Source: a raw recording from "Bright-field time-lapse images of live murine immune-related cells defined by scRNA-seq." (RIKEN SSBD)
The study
The depositors filmed single live mouse cells in bright field, then isolated each with an automated cell picker and profiled it by single-cell RNA sequencing, which gave its type. One set covers three cell lines (T cell, leukemia, hematopoietic progenitor); the other covers primary CD4+ T, CD8+ T and B cells from blood.

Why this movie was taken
It is one of many recordings pairing a cell's appearance over time with its sequenced type, and was not chosen for any event. This cell was typed as the hematopoietic progenitor line; the three lines were apparently imaged as a mixture (inferred from the file name). Nikon Ti2-E inverted microscope, 20x objective, transmitted light, one focal plane, no reporter: grey level is optical contrast and depends on focus. Single panel, 30 frames, 1 min apart, 0 to 29 min. The field is a 32 x 32 µm crop, enlarged 4x to 400 x 400 px (0.08 µm per pixel as shown; original 0.32 µm), with fixed contrast and no frames averaged or dropped. The crop appears re-centred on the cell in each frame, so travel cannot be measured. No treatment is recorded; medium, temperature and substrate are unknown.

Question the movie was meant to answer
No specific question is stated; what do the cell's outline, size and internal texture look like over 29 min, and do they change or stay the same?

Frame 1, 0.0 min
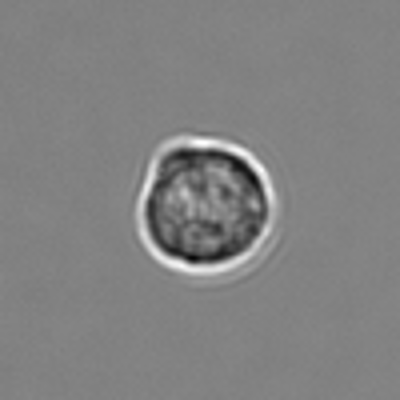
This is a single mouse hematopoietic progenitor, a blood-forming cell of a cultured line that normally grows in suspension. Such cells usually have a large nucleus in a thin rim of cytoplasm crowded with mitochondria and vesicles. Beneath the membrane, an actin-myosin cortex holds the cell round against its internal pressure. Where the cortex weakens or detaches, pressure can push out a bleb, and where actin polymerises, the membrane can advance as a ruffle or pseudopod. Filming for 29 min before sequencing asks how far outline, size and texture vary in a cell whose type is then read from its RNA.

At the start the cell is about 10 µm across and nearly round, as expected if it is weakly attached and under cortical tension. The tension is not uniform in effect: one side carries a low, broad shoulder with a shallow dip beside it, probably a small bleb or blunt protrusion, though one frame cannot show whether it is growing or retracting. On the opposite side a faint second edge lies about 1 µm outside the cell's bright rim, perhaps a thin skirt of clear cytoplasm. The unbroken edge and the mottled interior suggest an intact cell full of organelles, with no sign of shrinkage, fragmentation or a cleavage furrow. Without a label, the nuclear boundary cannot be assigned securely, and the grain inside depends partly on focus.

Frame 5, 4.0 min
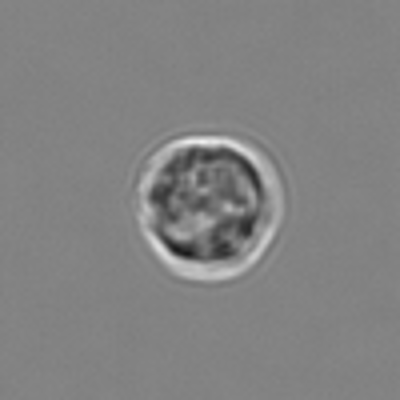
The progenitor's cortex is remodelling minute by minute while the cell stays rounded. The first shoulder is gone by 1 min, and a blunt bump at a different site at 2 min has flattened by 3 min. This supports the earlier reading of a transient protrusion: blebs typically expand in 10–30 s and are pulled back over 1–2 min as a contractile cortex re-forms beneath the membrane (PMC4632591). One-minute sampling cannot tell these from short-lived ruffles, or exclude the cell rolling its bumps in and out of view.

The faint skirt of 0 min has become a distinct pale, organelle-poor margin by 1 min, bordering part of the granular body and shifting in position and width; by 4 min it is broad along about half the circumference. It may be a shallow bleb or thin cytoplasmic skirt that organelles have not entered, though defocus or tilt could also widen the rim. The interior mottling rearranges too, through organelle motion, rotation or focus. The granular body remains about 9–10 µm across, so there is no clear sign of swelling or shrinkage.

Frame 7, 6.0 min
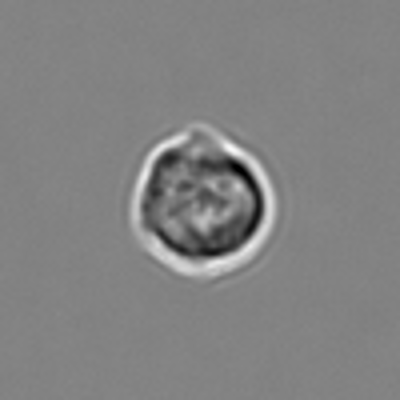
The progenitor has cleared its broad pale margin and pushed out a narrower protrusion elsewhere, so the surface activity is moving around the cell rather than building one lasting front. At 5 min the granular body again lies close to most of the edge, and the outline has become angular, with flattened stretches meeting at blunt corners. The cortex was probably pulling unevenly as the margin retracted, although a change of tilt or focus could also narrow the margin.

By 6 min a tapered, mostly organelle-poor bump about 2–3 µm wide at its base rises roughly 1 µm above the neighbouring surface, where none stood out a minute earlier. Membrane and clear cytoplasm have probably advanced ahead of the organelles. Its tapered shape slightly favours an actin-driven ruffle or small pseudopod over a round, pressure-driven bleb, but a retracting bleb could look similar. The granular body stays near 9–10 µm, so the cell is reshaping without clear swelling or shrinkage.

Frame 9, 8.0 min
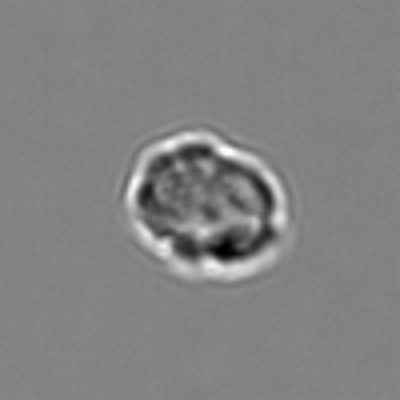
The progenitor has shifted from small bumps at single sites to deforming its whole body. The tapered protrusion is gone by 7 min, so it lasted less than two minutes, and the outline is again compact and angular. This fits a short-lived ruffle or retracting bleb better than a stable pseudopod.

By 8 min the cell is longer and lobed: the granular body measures about 11 by 9 µm, with two unequal lobes separated by a notch on one side and a low bump across a shallow dip on the other. Dark contents reach into these lobes, unlike the earlier pale margin, so organelle-bearing cytoplasm has probably moved in with the membrane. Actomyosin may be squeezing some stretches of cortex while others yield, though rolling or refocusing could also expose lobes.

The larger projected outline need not mean swelling, since flattening would do the same. The notches are shallow and do not form a paired furrow, so nothing indicates division.

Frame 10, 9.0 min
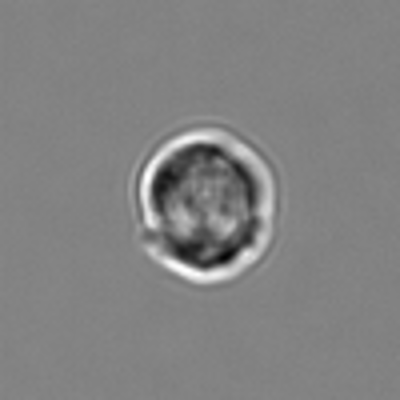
The progenitor has pulled in the lobes of a minute ago and is compact again, so the whole-body deformation was as short-lived as the earlier bumps. The notches have smoothed out, and the granular body now measures about 8.5 by 10 µm instead of 11 by 9 µm, with its long axis turned. Cortical tension has probably drawn the cell back toward a rounder, taller form; a smaller projected area need not mean lost volume. The coarse pattern inside matches that of 8 min best after a turn of about 25° in the same sense as the long axis, so the cell has probably also rolled a little, which would explain part of the new axis.

Recovery is not uniform. One end is bluntly pointed, a pale margin has widened along one flank, and on the opposite side a small grey projection about 1 µm wide interrupts the bright rim. That projection may be a tiny bleb, a microspike or a strand left as a lobe retracted, though an adhering particle could look the same. The prompt loss of the paired lobes further weakens any reading of division.

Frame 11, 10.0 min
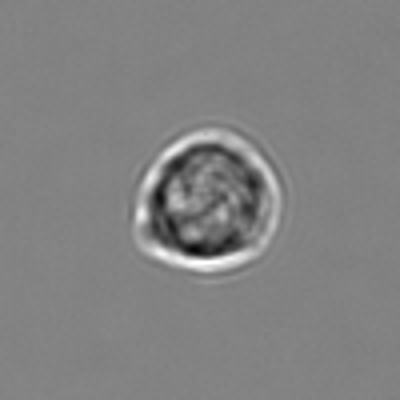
The progenitor has drawn its organelle-rich body into a rounder shape while the surrounding margin becomes three-cornered, so the two are not deforming together. The granular body is now about 9 by 9 µm, against 8.5 by 10 µm a minute ago, and its blunt point has flattened into a gently curved edge. Cortical tension has probably continued to round the cell, though a small roll could also shorten the long axis.

Where the small grey projection stood, the margin now forms a broader blunt corner with a smoother, nearly continuous border. This favours a bleb or small protrusion that widened at its base over an adhering particle, although a particle could have detached or left focus. On the opposite flank, a crescent of finely textured cytoplasm about 1 µm wide separates the dark organelles from the outer rim, probably a shallow bleb or skirt. The pale patches inside have rearranged again, consistent with organelle movement, rotation or refocusing.

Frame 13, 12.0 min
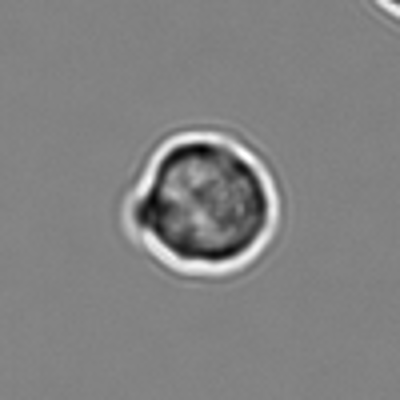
The progenitor has kept one protrusion going at roughly the same site since 9 min, longer than any earlier bump. The blunt corner swelled by 11 min into a lobe about 5 µm wide with dark contents, so organelle-bearing cytoplasm had probably followed the membrane outward. By 12 min its dark part has narrowed to a nub 2–3 µm across, capped by a pale margin that overhangs its base. The nub still reaches as far beyond the body as the lobe did a minute ago, a little over 1 µm, so the cortex is probably tightening around its base without having pulled it in. A compact uropod-like tail is possible, but cannot be shown without visible travel or a label.

The opposite crescent had become a low bulge by 11 min and is gone by 12 min. The granular body, leaving out the nub, is about 9 µm across and nearly circular, consistent with tension rounding the cell; its darker edge could also reflect focus. A single narrow nub does not indicate division. A neighbouring cell's edge has entered the field without contact, so one or both cells have moved, actively or by drifting.

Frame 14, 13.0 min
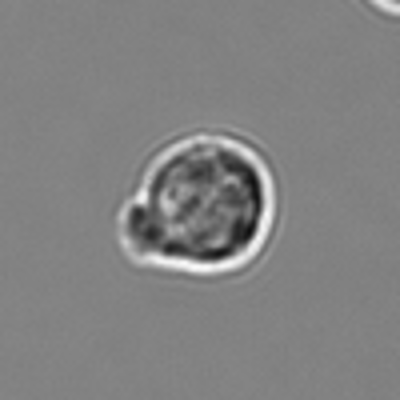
The progenitor has enlarged its nub, which is now a rounded lobe about 4–5 µm wide, reaching about 2 µm beyond the main body. Two dark clumps lie inside it, probably organelles carried in with the cytoplasm. Its base is lopsided: a sharp notch marks one side, while the other runs smoothly into the cell margin. The cortex may be constricting or holding firm at the notch while yielding on the open side, though a small roll could also show more of the lobe.

About four minutes at roughly one site suggests a lasting weak or specialised patch of cortex, which makes a uropod-like tail somewhat more plausible, though still unproven. The main body stays about 9 µm across, without clear shrinkage. Its finer mottling and thinner dark edge beside the notch could reflect organelle movement or focus.

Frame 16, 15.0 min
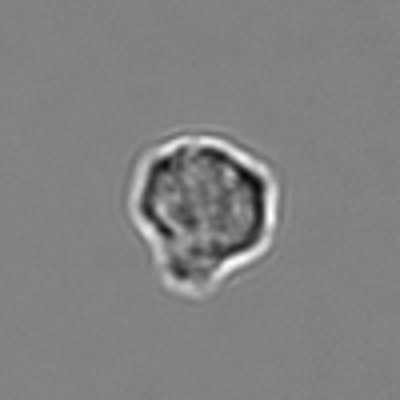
The progenitor still carries an organelle-bearing lobe, but the lobe has moved about 60° around the cell margin in two minutes. It may have turned with the whole cell, or the cortex may have yielded next to the old lobe while the earlier side was pulled in. The inside texture changes too much to decide. The sharp notch also switched sides by 14 min, and by 15 min both flanks curve gently into a broad neck. My 13 min idea of a lasting cortical patch therefore holds only if the cell rotated, and a uropod-like tail remains unproven.

The lobe is now about 4 µm wide and reaches 2–3 µm out. Granular cytoplasm runs into it without a visible break, so it is not being pinched off. Elsewhere, the outline has become angular, as at 5 min, probably under uneven cortical pull. The main body stays about 9–10 µm across, so the cell is redistributing its contents without clear loss of volume.

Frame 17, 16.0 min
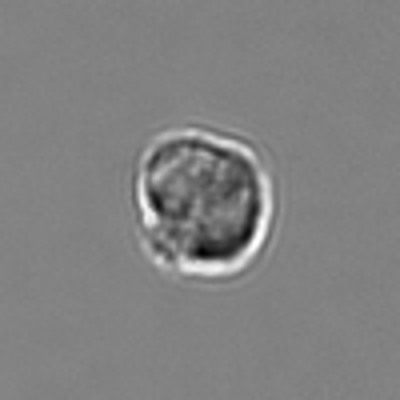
The progenitor has drawn its lobe back almost flush with the main body, so the neck of a minute ago has gone. At 15 min the lobe reached 2–3 µm out; now a patch about 4 µm wide stands less than 1 µm beyond the curve of the cell. Cortical contraction has probably returned cytoplasm to the body, though the lobe could instead have tipped out of the focal plane, which would also explain its faint, broken rim.

The patch still holds small dark grains, and sharp breaks in the bright rim mark both sides, so the site remains distinct from its neighbours. It lies roughly 25° around the margin from the earlier lobe, which a small roll or uneven retraction could produce.

Elsewhere the corners have smoothed into a rounder outline with one shallow dip, suggesting more even tension. The main body stays about 9–10 µm across, so pulling in the lobe brought no clear swelling.

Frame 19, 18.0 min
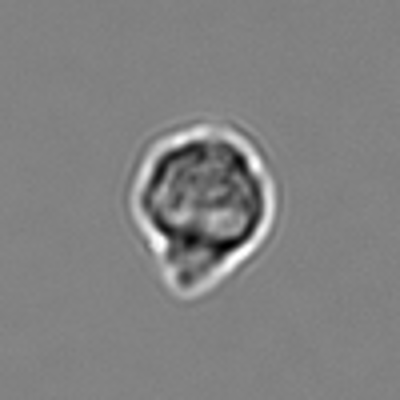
The progenitor has re-extended its lobe and reshaped it into a tapered, tail-like projection, giving the cell one clear long axis. By 17 min the nearly flush patch again stands out, with dark contents beneath a thin rim and a paler, finely textured strip between them and the main body. By 18 min it is about 4 µm wide at its base and reaches roughly 3 µm out, with a dark grain near its tip. The flattening at 16 min was therefore a brief pause or tilt, not lasting retraction.

A dark border now crosses the tail's base, perhaps where the nucleus-filled body meets organelle-bearing cytoplasm. In migrating leukocytes, a uropod holds organelles behind the nucleus. The lobe's recurrence and taper make this likelier, but travel cannot be seen. Its roughly 40° shift since 17 min could be bending, rolling or cortical change. The main body remains about 9 µm across, so extending the tail caused no clear shrinkage.

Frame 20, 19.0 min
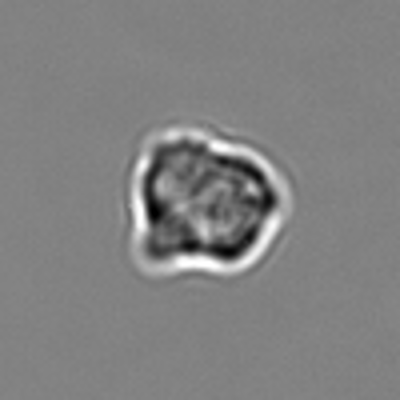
The progenitor has lost its single tail-like axis and now pushes out in three directions at once. The tapered tail has shortened within a minute to a blunt, grey-filled lobe about 3–4 µm wide, reaching only 1–2 µm out and lying roughly 30–40° around the margin from where the tail was. The coarse pattern inside turned by about 25° the same way, so part of that shift is probably the cell rolling. A low, slightly scalloped bulge and a pointed corner with dark contents have appeared elsewhere, separated by flat or dented stretches. The cortex is probably contracting along those stretches and forcing cytoplasm into the weaker places between them, much as at 8 min.

The extra protrusions weaken the uropod reading of 18 min, since a polarised cell should protrude away from its rear at one front. The dark border across the tail's base is now broken into patches beside the lobe, so it was not a stable nuclear boundary. The granular body spans about 10.5 by 9.5 µm, including the corners. The projected outline is the largest so far, which flattening or a longer perimeter would produce without swelling.

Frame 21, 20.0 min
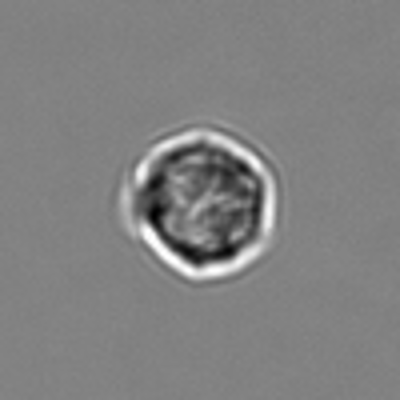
The progenitor has pulled in all three protrusions within a minute and rounded up, much as it did after its lobed phase at 8 min. The dents between the corners are gone, leaving an almost circular outline with short, flattened facets. The cortex has probably contracted more evenly and returned cytoplasm to the body, though a roll could also hide some corners.

Rounding is incomplete at one site. A gap about 3 µm wide interrupts the bright rim, with grey contents between two dark clumps and a faint cap about 1 µm beyond. This resembles the nearly flush patch at 16 min, so it may be the same lobe drawn in or tipped out of focus. It lies roughly 40° around the margin from the 19 min lobe, on a formerly flat stretch, so a new bleb is equally possible.

The granular body spans about 9–10 µm, without clear volume loss. Its finer, strand-like texture could reflect organelle rearrangement or focus.

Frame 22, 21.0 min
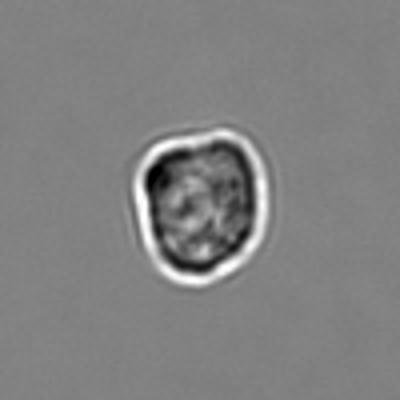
The progenitor has closed the last gap in its outline and lengthened slightly, so the rounding at 20 min was a brief stage rather than a resting shape. A continuous rim now runs where the grey patch and faint cap were, and no separate lobe stands out. The cortex has probably drawn the remaining lobe into the body, although the lobe could have rolled above or below the focal plane. A dense clump about 2 µm across lies under a blunt corner roughly 30° from the old gap. It may be organelles returned from the lobe, but the two earlier clumps cannot be traced into it.

The granular body now measures about 9 by 10.5 µm, with a shallow dent between two shoulders at one end, probably from uneven cortical pull. The projected area is nearly unchanged, so there is no clear volume loss. The interior strands have given way to coarser patches through organelle motion, rotation or focus, and the single dent is no division furrow.

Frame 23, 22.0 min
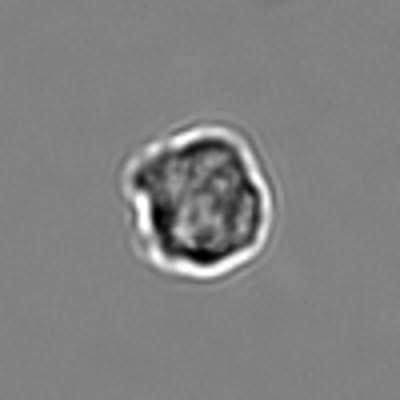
The progenitor has pushed out a lobe again, at the blunt corner where a dense clump lay under the membrane a minute ago. The corner now has a base about 4–5 µm wide and stands roughly 1 µm beyond the adjoining flank, with a sharp step on one side, a thin, broken rim and grey granular contents ending in a small dark grain. Cytoplasm and organelles have probably flowed into a yielding patch of cortex, as in earlier lobes, though a roll could also have brought it into view. The closure at 21 min was therefore a pause or a tilt rather than lasting retraction.

The cell has also regained corners elsewhere. The end dent has smoothed out, but a low bulge with a paler pocket has formed on the flank opposite the lobe, and a faint cap lies outside the rim near the lobe, perhaps a tiny bleb. This again suggests uneven cortical contraction. The granular body, about 10 by 10 µm including the lobe, shows no clear volume loss.

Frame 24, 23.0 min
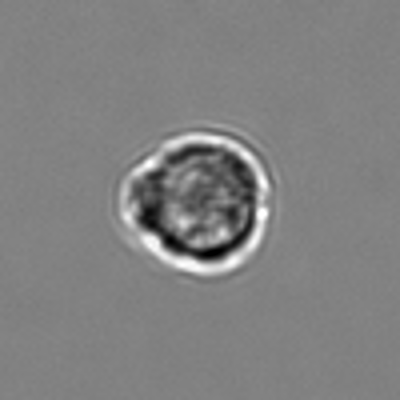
The progenitor has broadened its lobe and rounded up elsewhere, so the scattered corners have given way to one blunt end and a single long axis. The base has widened from about 4–5 to 6 µm, and the sharp step beside it is now a gentle bend, so the once-firm cortex there has probably yielded and let granular cytoplasm spread in. The lobe's centre lies roughly 15–20° toward that side, which a small roll could also produce.

The opposite bulge and its pale pocket are gone, leaving a smooth arc broken by a small gap and bright spot, perhaps a membrane fold. More even cortical tension there may have pushed cytoplasm toward the lobe.

A patchy dark border again crosses the lobe's base, as at 18 min, but that one did not last, so it is weak evidence for a nuclear edge or uropod. The granular body, about 10 by 9 µm including the lobe, shows no clear volume loss.

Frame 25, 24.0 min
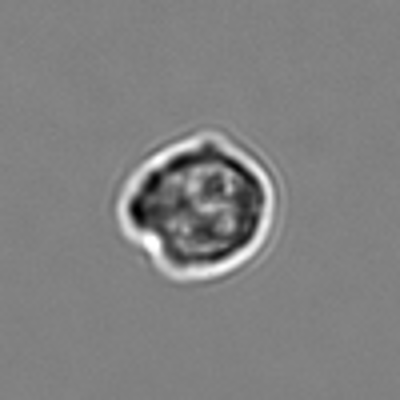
The progenitor has let its lobe merge with the body along one flank while denting sharply at the other, so the cortex is acting differently on the two sides of the same protrusion. The lobe's former step on the first flank is now a nearly straight slope. On the other, a gentle bend has become a notch about 1 µm deep, with a bright spot where the surface folds in. Actomyosin has probably contracted locally at the notch, much as at the lopsided base at 13 min, though a small roll could bring a fold into profile. With no matching dent opposite, this is not a division furrow.

The dark border across the lobe's base has gone, and dark clumps now lie at its outer edge, so that border was not a stable nuclear edge. A new grey-filled point about 1–1.5 µm wide has risen elsewhere, probably a small ruffle or bleb, and the gap in the opposite arc has closed. The granular body, about 10.5 by 9 µm, shows no clear volume loss.

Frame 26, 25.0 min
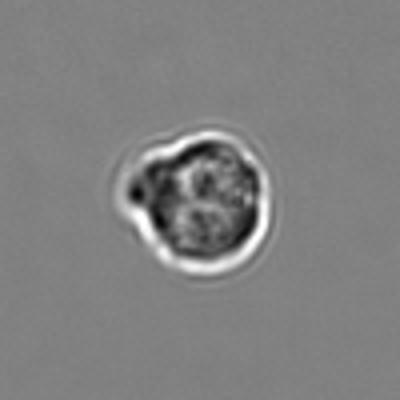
The progenitor has re-separated its lobe from the body by easing the cortex on one flank and drawing it in on the other. The sharp notch of a minute ago has opened into a long, gently concave slope, so that local contraction has probably relaxed, while the flank that had merged into a straight line now carries a shallow dip. The coarse pattern inside the body stays in place between these two minutes, so the folds probably changed through the cortex rather than through a large roll. Part of that pattern is two rounded patches divided by a pale line; they may belong to the nucleus, but cannot be assigned without a label. Dips now lie on both sides of the lobe, but the broad, lopsided neck, about 5 µm across, frames only a small bulge, so division remains unlikely.

The lobe tapers to a compact dark grain about 1 µm wide, set apart from the body by greyer cytoplasm. It may be part of the outer dark clump of 24 min, carried about 1.5 µm around the margin. The small point elsewhere has gone within a minute, fitting a brief ruffle or bleb. The main body has rounded to about 9 µm without clear volume loss.

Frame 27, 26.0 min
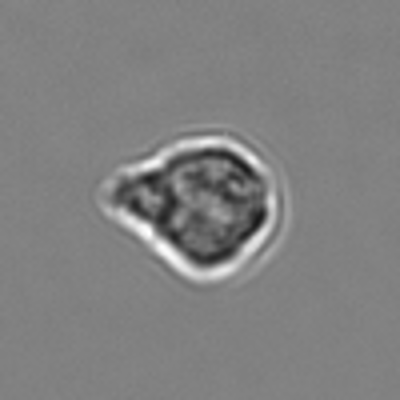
The progenitor has drawn its lobe out into a tapered tail and has begun to spread a thin clear margin at the opposite end, restoring the single long axis last seen at 18 min. The tail reaches about 4 µm from the main body, on a base of similar width, and the granular cell has lengthened from about 10.5 to 12.5 µm in a minute. Straightened flanks and a slightly narrower main body, about 8 by 9 µm, suggest that the cortex is squeezing cytoplasm into the tail. The coarse pattern inside the body has turned by only about 10°, so the tail is probably a real extension rather than an old one rolled into profile.

Dark clumps now surround a pale centre inside the tail, so the single grain of 25 min has dispersed, moved or left focus. A pale cap about 1 µm deep leads the tip, probably membrane and clear cytoplasm ahead of the organelles. Opposite the tail, a faint second edge has appeared 1–1.5 µm outside the rim along about a quarter of the margin, like the organelle-poor skirt of the first minutes. Migrating T cells pair a thin actin-rich front with a rear uropod (PMC2808253) about 3–5 µm long and up to 3 µm wide (PMC2276041). This cell's tail matches in length but is broader, so a uropod-like rear is more plausible here than before, though earlier tails vanished within minutes. No paired furrow indicates division.

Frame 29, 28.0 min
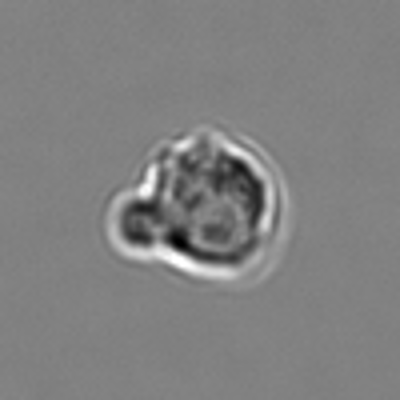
The progenitor has turned its tapered tail into a rounded, necked knob and then shortened it, while the clear margin away from the tail has spread. By 27 min the pale cap had given way to dark contents around a pale centre, so organelles had probably filled the tip, and the granular cell stayed near 12.5 µm long. By 28 min the length has dropped to about 11.5 µm, leaving a knob about 3 µm wide with a sharp notch on one flank and a shallow dip on the other. The cortex is probably constricting the base while drawing cytoplasm back. Grey contents still join knob to body, so neither pinching off nor division is shown.

The pale, organelle-poor margin follows a third or more of the circumference at 27 min, about 1.5 µm outside the rim, and lies directly opposite the knob at 28 min. It is probably a thin skirt or shallow bleb, and with it the cell's projected outline is about a fifth larger than at 25 min, which spreading can produce without added volume. Knob and skirt together look like a briefly polarised cell. The knob has kept roughly one side since 23 min; its shift of about 25° in the last minute goes with a similar turn of the pattern inside, so the cell has probably rolled. A grey-filled point on another side, faint at 27 min and now about 2 µm wide, shows that protrusion is not confined to one axis.

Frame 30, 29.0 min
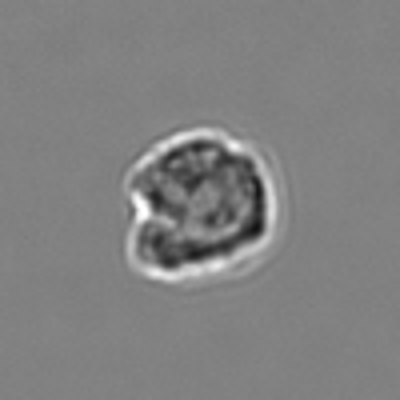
The progenitor has drawn its knob back into the body and narrowed the clear skirt opposite, ending on another retraction rather than pinching off or dividing. The knob is now a blunt lobe about 4 µm wide, almost flush with the cell, and overall length has fallen from about 11.5 to 10.5 µm. Its shallow dip has smoothed away, while the opposite notch remains about 1–1.5 µm deep and continues inward as a pale crease, probably folded membrane where cortex is still contracted. The grey-filled point has also gone, and a grey corner has formed beside the notch.

The lobe lies about 30° further around the margin. A pale arc around dark patches inside the body has swung round in the same sense, so part of the shift is probably the cell rolling again, added to cortical retraction; the match is too weak to give their shares.

Over 29 min, the outline changed almost every minute and the texture nearly as often, without fragmentation. The projected outline ends about a fifth larger than it began, as lobes and a thin margin would give, so spreading is likelier than a change of volume. The recurrent tail never became a lasting rear, so a uropod remains unproven.

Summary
This hematopoietic progenitor behaves as a soft, weakly attached cell whose shape probably reflects internal pressure balanced against an actomyosin cortex. Where the cortex yields or actin pushes, cytoplasm moves outward; where it contracts, the cell rounds up. The cell began nearly round at 0 min, and until 6 min it made small, mostly organelle-poor bumps and a pale margin that came and went. At 8 min the whole body became lobed, then compacted by 9 min. From 11 min an organelle-bearing lobe recurred, shifting around the margin: tail-like at 18 min, blunt and joined by other corners at 19 min, almost rounded away at 20–21 min, and back at 22–23 min. From 26 to 28 min the longest tail (granular cell about 12.5 µm long) faced a returning clear margin on the far side, as if the cell were briefly polarised. The tail became a necked knob and was nearly flush by 29 min, leaving a deep notch. The cell neither divided nor fragmented, and no lasting rear formed.

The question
The movie answers it partly. The outline clearly changes: compare the nearly round cell at 0 min, the three-cornered margin at 10 min, the tail at 18 min, the broad lobe at 23 min and the notched body at 29 min. Most changes reverse within minutes. The main body is steadier, about 8–10 µm across. The projected outline, bright rim included, is not constant: about 110–115 µm² in the first minutes, 120–135 from 18 to 25 min, and 135–145 from 26 min, when tail and clear margin were both out. Spreading and protrusion would explain this, and one focal plane cannot prove constant volume. The interior stays granular while its pattern changes in most frames. Usually organelle motion, rolling and focus cannot be separated, but the pattern stays nearly in place from 24 to 26 min while the tail extends, so that change is real shape change, whereas from 27 to 29 min pattern and knob turn the same way, suggesting some rolling. Migration cannot be judged in a re-centred crop.

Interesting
1. Large organelle-bearing lobes appeared only after about 8–11 min, but the early clear margin was not replaced: it returned at 26–29 min. The cell may be settling, polarising or responding to imaging stress. I am fairly sure of the sequence, but not of its cause. Three other cells of this line differ: one extends a clear crescent nearly 3 µm wide late in its recording, one shows a knob and a narrow tail in most frames sampled, and one only changes its corners. Filming more cells at controlled temperature, with varied light dose and a viability dye, would test whether time or light drives it.

2. From 23 to 27 min the lobe or tail kept one side within about 20°, and from 26 min it faced the clear margin. It could be a short-lived uropod and front, or a repeatedly weak cortical patch; confidence is low to moderate. Uncropped tracking with labelled nucleus, ezrin and myosin would show whether it marks a rear. Myosin or ROCK inhibition would test whether contraction drives it.

3. Notches often formed on one flank of the lobe, and at 29 min one continued inward as a pale crease. Local contraction may fold the membrane, or may press on the nucleus. The notch is clear; its mechanism is a guess. Three-dimensional imaging of membrane, F-actin and DNA would distinguish these from a fold tilted into view.

